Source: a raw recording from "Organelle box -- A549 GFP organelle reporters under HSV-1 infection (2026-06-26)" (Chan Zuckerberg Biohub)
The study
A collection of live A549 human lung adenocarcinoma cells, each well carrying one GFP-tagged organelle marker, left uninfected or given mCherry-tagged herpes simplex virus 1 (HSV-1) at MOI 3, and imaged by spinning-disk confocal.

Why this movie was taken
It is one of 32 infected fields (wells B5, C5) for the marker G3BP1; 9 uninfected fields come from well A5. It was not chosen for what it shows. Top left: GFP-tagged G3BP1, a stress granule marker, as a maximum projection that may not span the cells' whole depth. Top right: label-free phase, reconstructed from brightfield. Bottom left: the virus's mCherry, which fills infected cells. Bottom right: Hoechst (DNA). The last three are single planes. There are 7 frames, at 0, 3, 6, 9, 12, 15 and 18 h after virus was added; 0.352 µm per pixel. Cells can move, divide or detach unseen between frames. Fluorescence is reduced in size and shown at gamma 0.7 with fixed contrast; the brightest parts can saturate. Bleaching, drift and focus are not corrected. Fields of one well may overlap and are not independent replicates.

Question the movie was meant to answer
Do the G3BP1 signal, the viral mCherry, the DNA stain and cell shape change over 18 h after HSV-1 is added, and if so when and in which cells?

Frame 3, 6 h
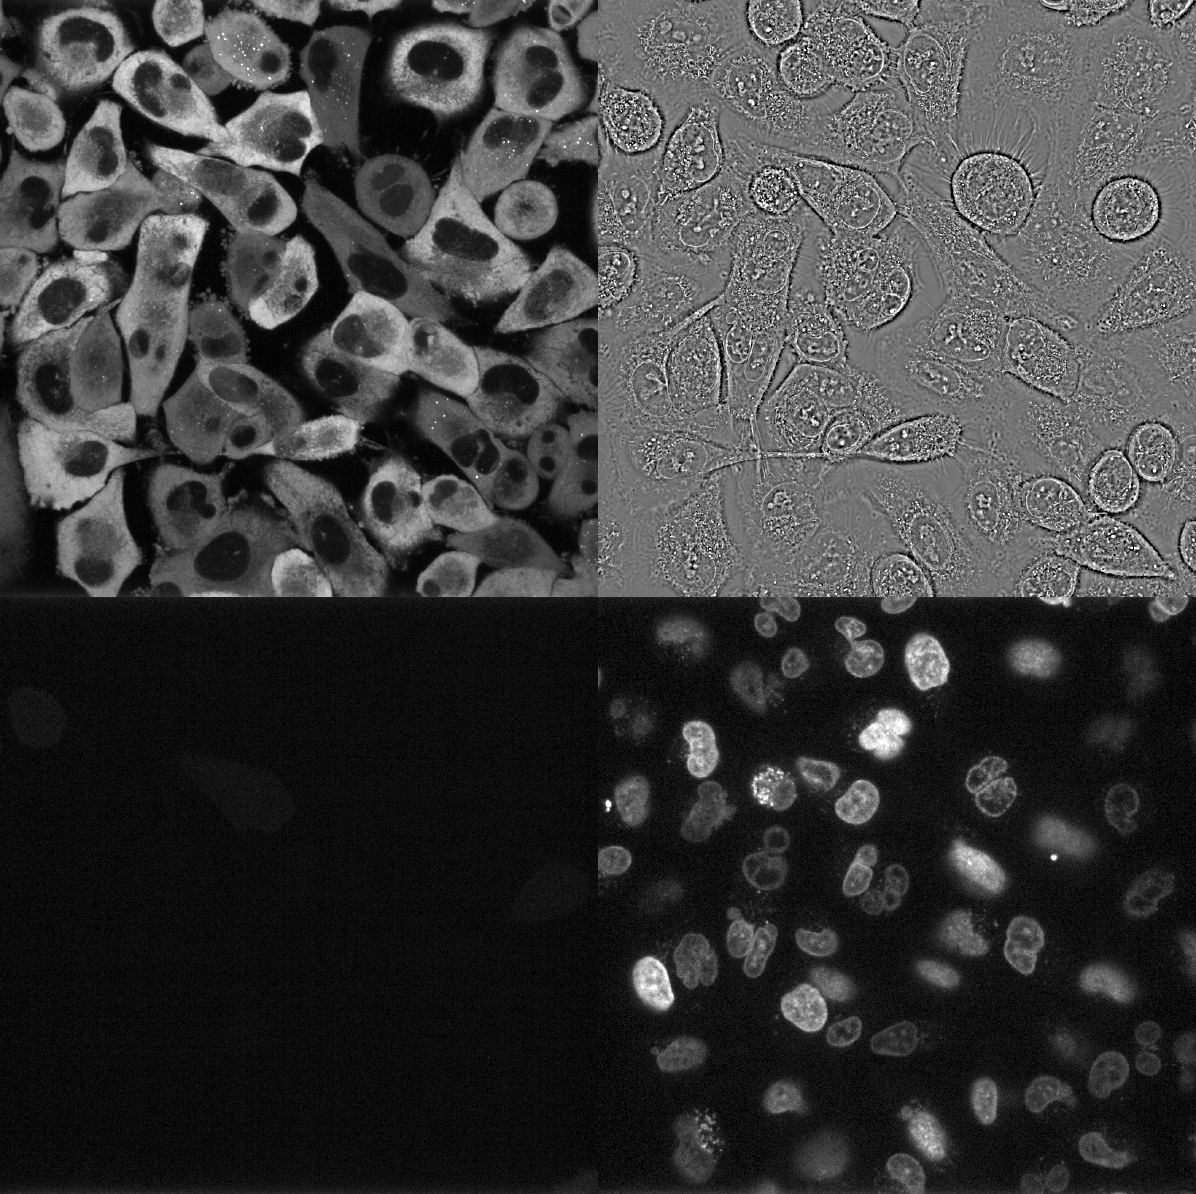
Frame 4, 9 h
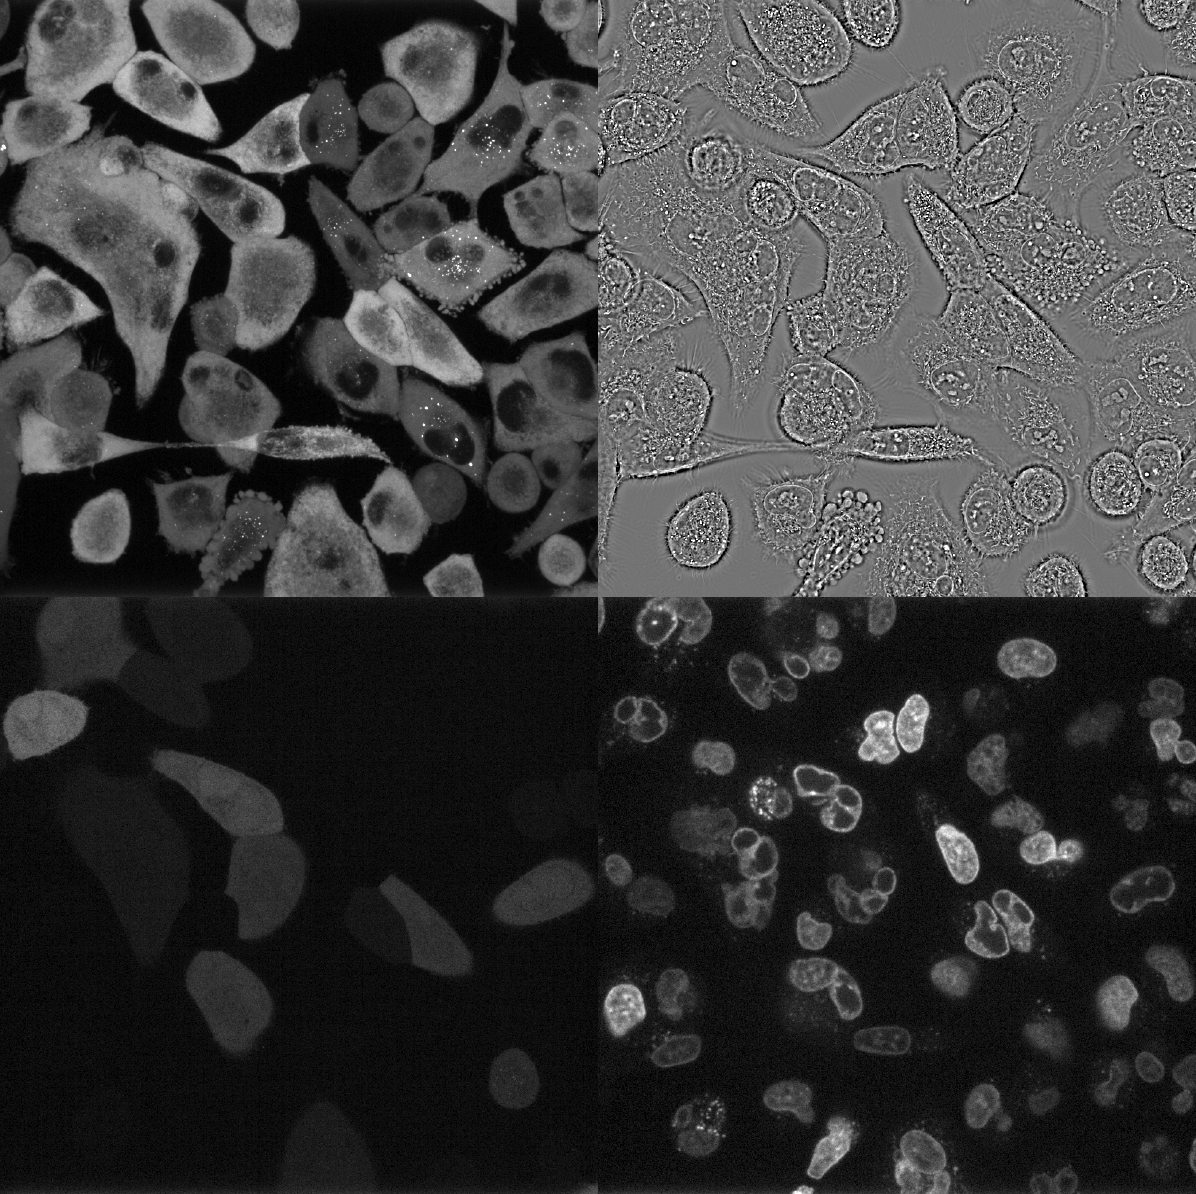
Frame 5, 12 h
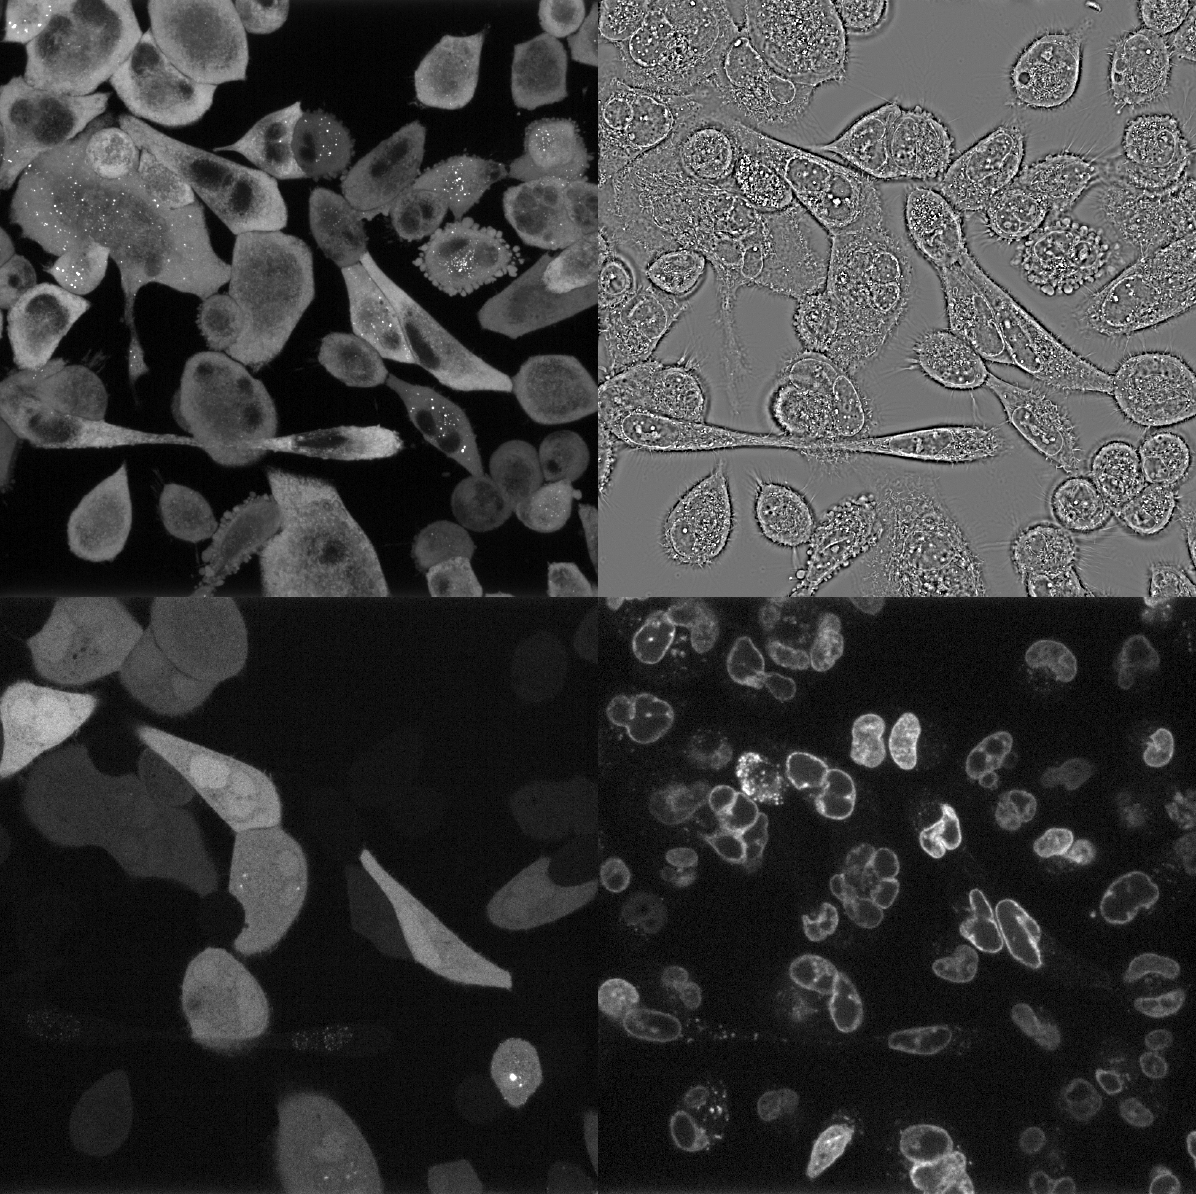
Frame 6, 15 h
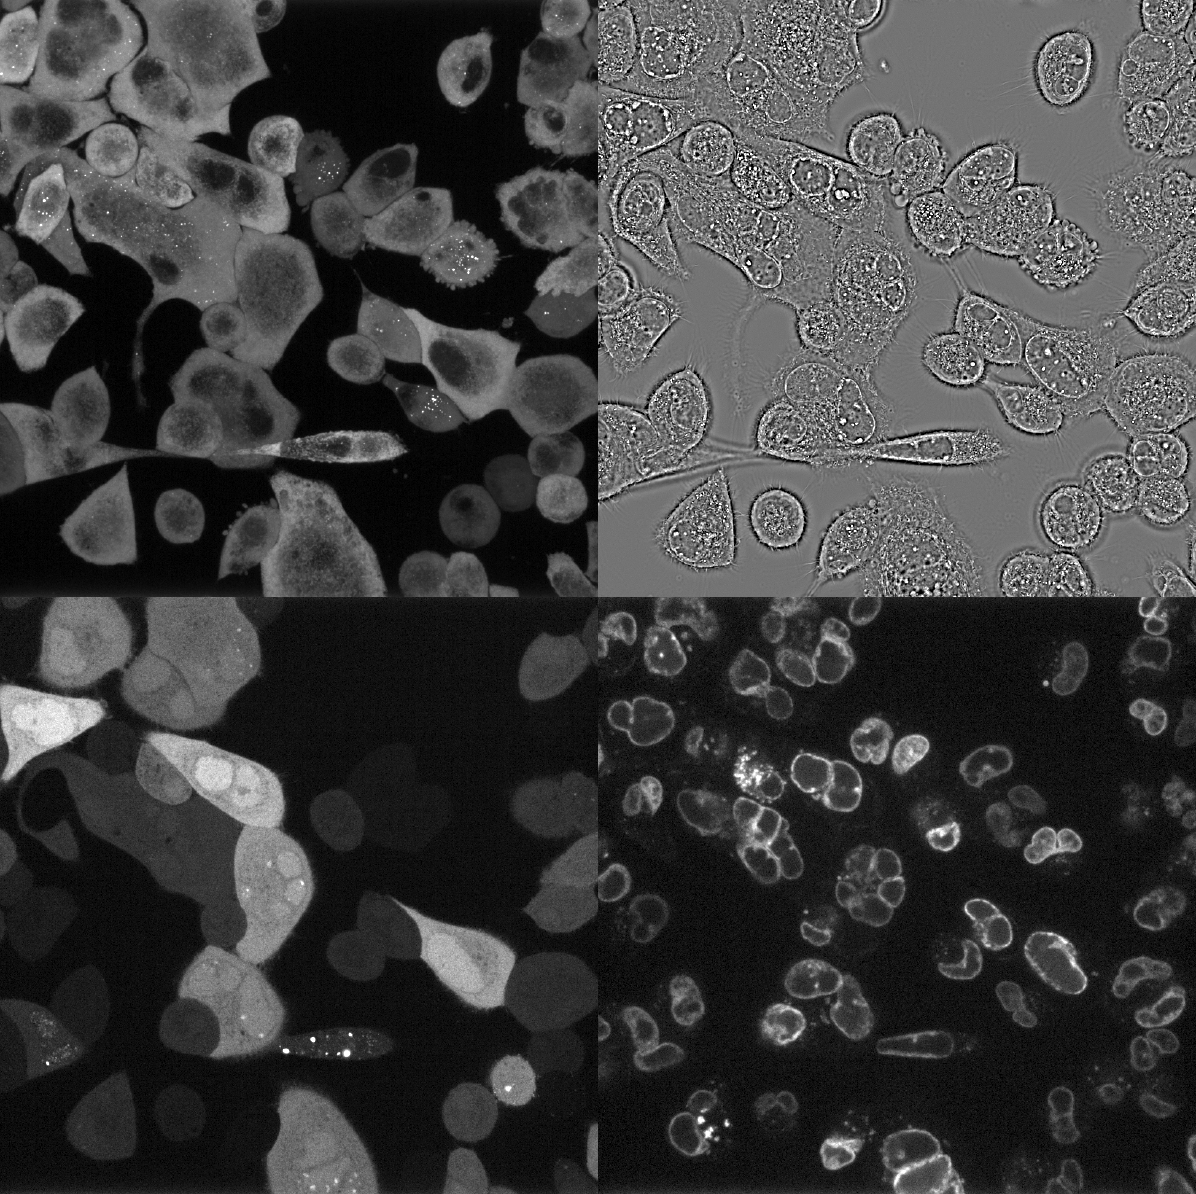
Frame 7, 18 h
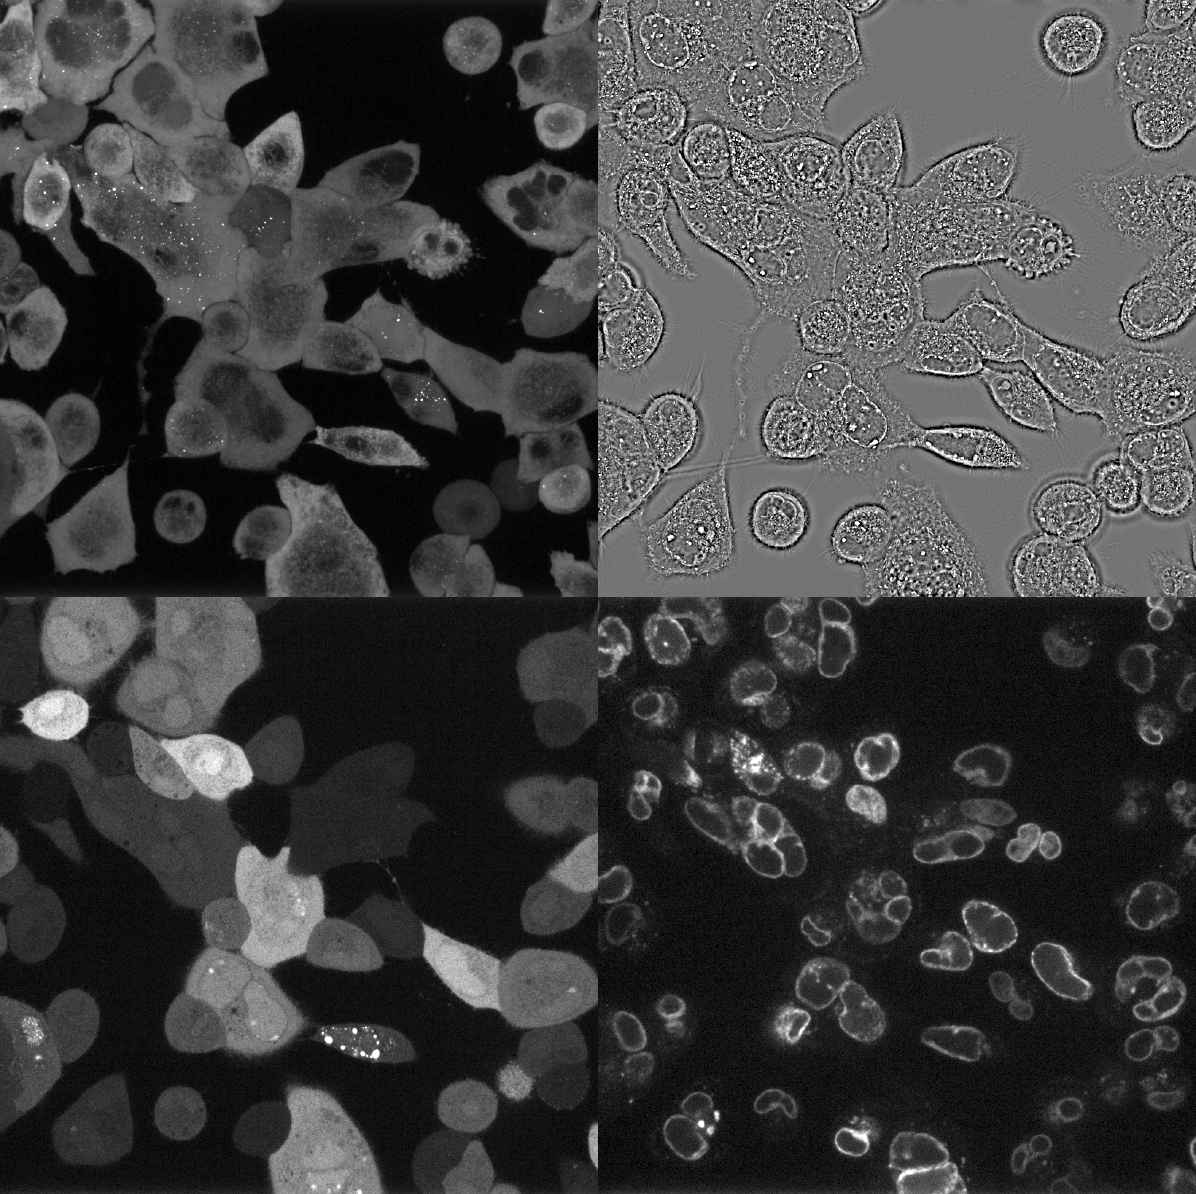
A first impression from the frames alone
G3BP1 puncta and strong mCherry rarely share a cell. In the frames, G3BP1 puncta sit mainly in cells with little or no mCherry, while nearly all bright cells keep G3BP1 diffuse. HSV-1 ICP34.5, Us11 and vhs are known to oppose PKR signalling or destroy the mRNA that granules need. Two opposite causes fit: viral antagonists may prevent granules where gene expression is strong, or translational arrest may block mCherry synthesis where granules form. The second would make reporter-negative cells an arrested infected class rather than uninfected cells. The notes report no rise in puncta in uninfected fields.

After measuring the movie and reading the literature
Cells with G3BP1 dots rarely light up virus
In four filmed fields of lung cancer cells exposed to herpes simplex virus, cells with small dots of the protein G3BP1 at 9-12 hours mostly lacked the virus's red reporter (64 of 279 dark cells had dots, against 5 of 155 red ones), but whether the dots stop the virus, or these cells are infected at all, is untested.

HSV-1 infection of these A549 cells is uneven: by 12 h some are bright with the viral reporter and have emptied, rim-stained nuclei, while neighbours remain dark. The first reader proposed that G3BP1 dots occur mainly in dark or dim cells. Measurement supports this, with limits.

Four tests the cause would need could not be run: viral ICP4 or genomes in the dotted cells, translation, granule composition, and PKR or RNase L loss. A fifth, following cells to 18 h, came out partly against a lasting block.

A compact-spot detector found at most 2 puncta-rich regions per frame in either uninfected field, and 8-11 in each infected field at 9 h. In four infected fields from two wells, puncta occurred in 39 of 181 mCherry-negative and 0 of 50 positive regions at 9 h, and 25 of 98 against 5 of 105 at 12 h. Every GFP quartile agreed. The contrast weakens to 7 of 19 against 21 of 179 at 18 h, and is lost in C5_13. At 6 h there is too little mCherry to test. The multinucleate cell is an exception.

Linked over one 3 h step, 3 of 52 puncta-bearing dark regions turned on mCherry, against 80 of 239 puncta-free ones. The first step, 6-9 h, barely contributes (2/11 against 23/97). From 9 h, puncta-free regions gained puncta about equally whether bright or dark (16/207, 8/142), which weakens simple suppression by strong expression. Yet in chains to 18 h, 8 of 14 puncta starters ended mCherry-positive (puncta-free 33 of 38) and only 5 of 14 kept puncta. Several links are doubtful, so I claim delay over one step only. Five cells picked by eye stayed dark while followed; they are examples, not a rate.

Nuclear rim ratio in dotted dark cells (1.15) lies between uninfected (0.82) and mCherry-positive (2.16), below dot-free dark cells (1.31). That fits stalled infection or no infection, and focus can shift it. The GFP projection against one mCherry plane could create some dark dotted cells, but matching for GFP and area leaves the pattern.

The record reports nothing. The nearest paper opened describes replication-dependent G3BP1 puncta with reduced translation in HSV-1-infected HT1080 cells at 24-36 h. A review says HSV-1 F and KOS do not accumulate stress granules. Poxvirus granules accompany abortive infection, and RNase L bodies in A549 look similar. What remains new, in a limited search, is the per-cell inverse relation with a reporter at 9-12 h. The deciding test is ICP4 or viral genome staining in tracked dotted dark cells.

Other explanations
1. Strong viral expression suppresses granules (about 20%). FOR: 0/50 at 9 h and 5/105 at 12 h; HSV proteins counter eIF2 kinases. AGAINST: from 9 h new puncta arise in 16/207 mCherry+ and 8/142 negative regions; few events, link errors possible. Both causes could act.
2. Exposed but uninfected or bystander cells respond to virus, inoculum or neighbours (about 25%). FOR: filled nuclei in 3 of 5 followed cells; lowest rim ratio of the virus-well classes. AGAINST: rim ratio above uninfected (1.15 vs 0.82), though retraction and focus could do that.
3. Dying or stressed cells that make little new protein (about 10%). FOR: several puncta cells bleb; this would also produce the 3/52 result. AGAINST: three followed C5_1 cells stay smooth to 18 h.
4. Projection, plane, thickness or segmentation (about 10%). GFP is a maximum projection and mCherry one plane, so a cell above or below that plane would read dark while still showing puncta, and overlapping cells could be mis-assigned. This could produce some cases. AGAINST as the whole cause: direction holds in all GFP quartiles and with area adjusted at 9-12 h, and 50 nuclei were detected in-plane in puncta mCherry-low regions; but the record does not say that Hoechst and mCherry share one plane. No averaging was used. The 3 h excerpting limits links.
Granule identity is separate: small round G3BP1 foci in A549 also fit RNase L-dependent bodies.

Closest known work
Nearest: PMC13431489 (opened): HSV-1 at MOI 1 in HT1080; G3BP1 puncta go with low puromycin incorporation, need replicating virus (UV-inactivated virus gives none), and rise at 24-36 h in GFP-G3BP1 cells; PERK/STING dependent. Same: G3BP1 puncta in HSV-1-infected cultures. Different: later, another line, no per-cell comparison with a viral reporter in the passages read. Its need for replication argues against purely uninfected puncta cells.
Left as new: the per-cell inverse relation with a reporter at 9-12 h and the one-step delay, in A549.
PMC4810271 (opened): review; SGs do not accumulate with HSV-1 F and KOS, but do late with vhs-defective HSV-1.
PMC6821131 (opened): vhs limits dsRNA; in restrictive cells vhs-null virus triggers PKR, SGs and poor late translation.
PMC7008361 (opened): RNase L-dependent bodies, small round G3BP1 foci in A549 after poly(I:C); no HSV in the passages read.
PMC4926189 (opened): review; poxvirus antiviral granules associate with abortive infection, with a few forming spontaneously in wild type. Same general idea, different virus.
PMC12011305 (opened): without ADAR1, HSV-1 triggers PKR arrest and replicates less, including in A549; no puncta in the returned passages.
PMC6814756 (not opened, abstract): single-cell RNA-seq of HSV-1; heterogeneity, not granules.

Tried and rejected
Permissive spot detector: false positives in uninfected texture, replaced. Strict exclusivity: rejected, mCherry+ regions carry puncta at 15-18 h (31/328). A lasting puncta/dark state: not supported by chains (8/14 ended mCherry+, 5/14 kept puncta), whose links are doubtful in either direction. Nuclear rim ratio as proof of infection: rejected, since focus and retraction shift it. Equal effect from 6 to 18 h: rejected, 6 h has only 6 mCherry+ regions and the late contrast is weaker. The one-step test is not matched for GFP, cell death or focus, and linking favours cells that move and change little. Two infected wells and one uninfected well allow no well-level statistics. ICP4, p-eIF2alpha and poly(A) are not in the data.

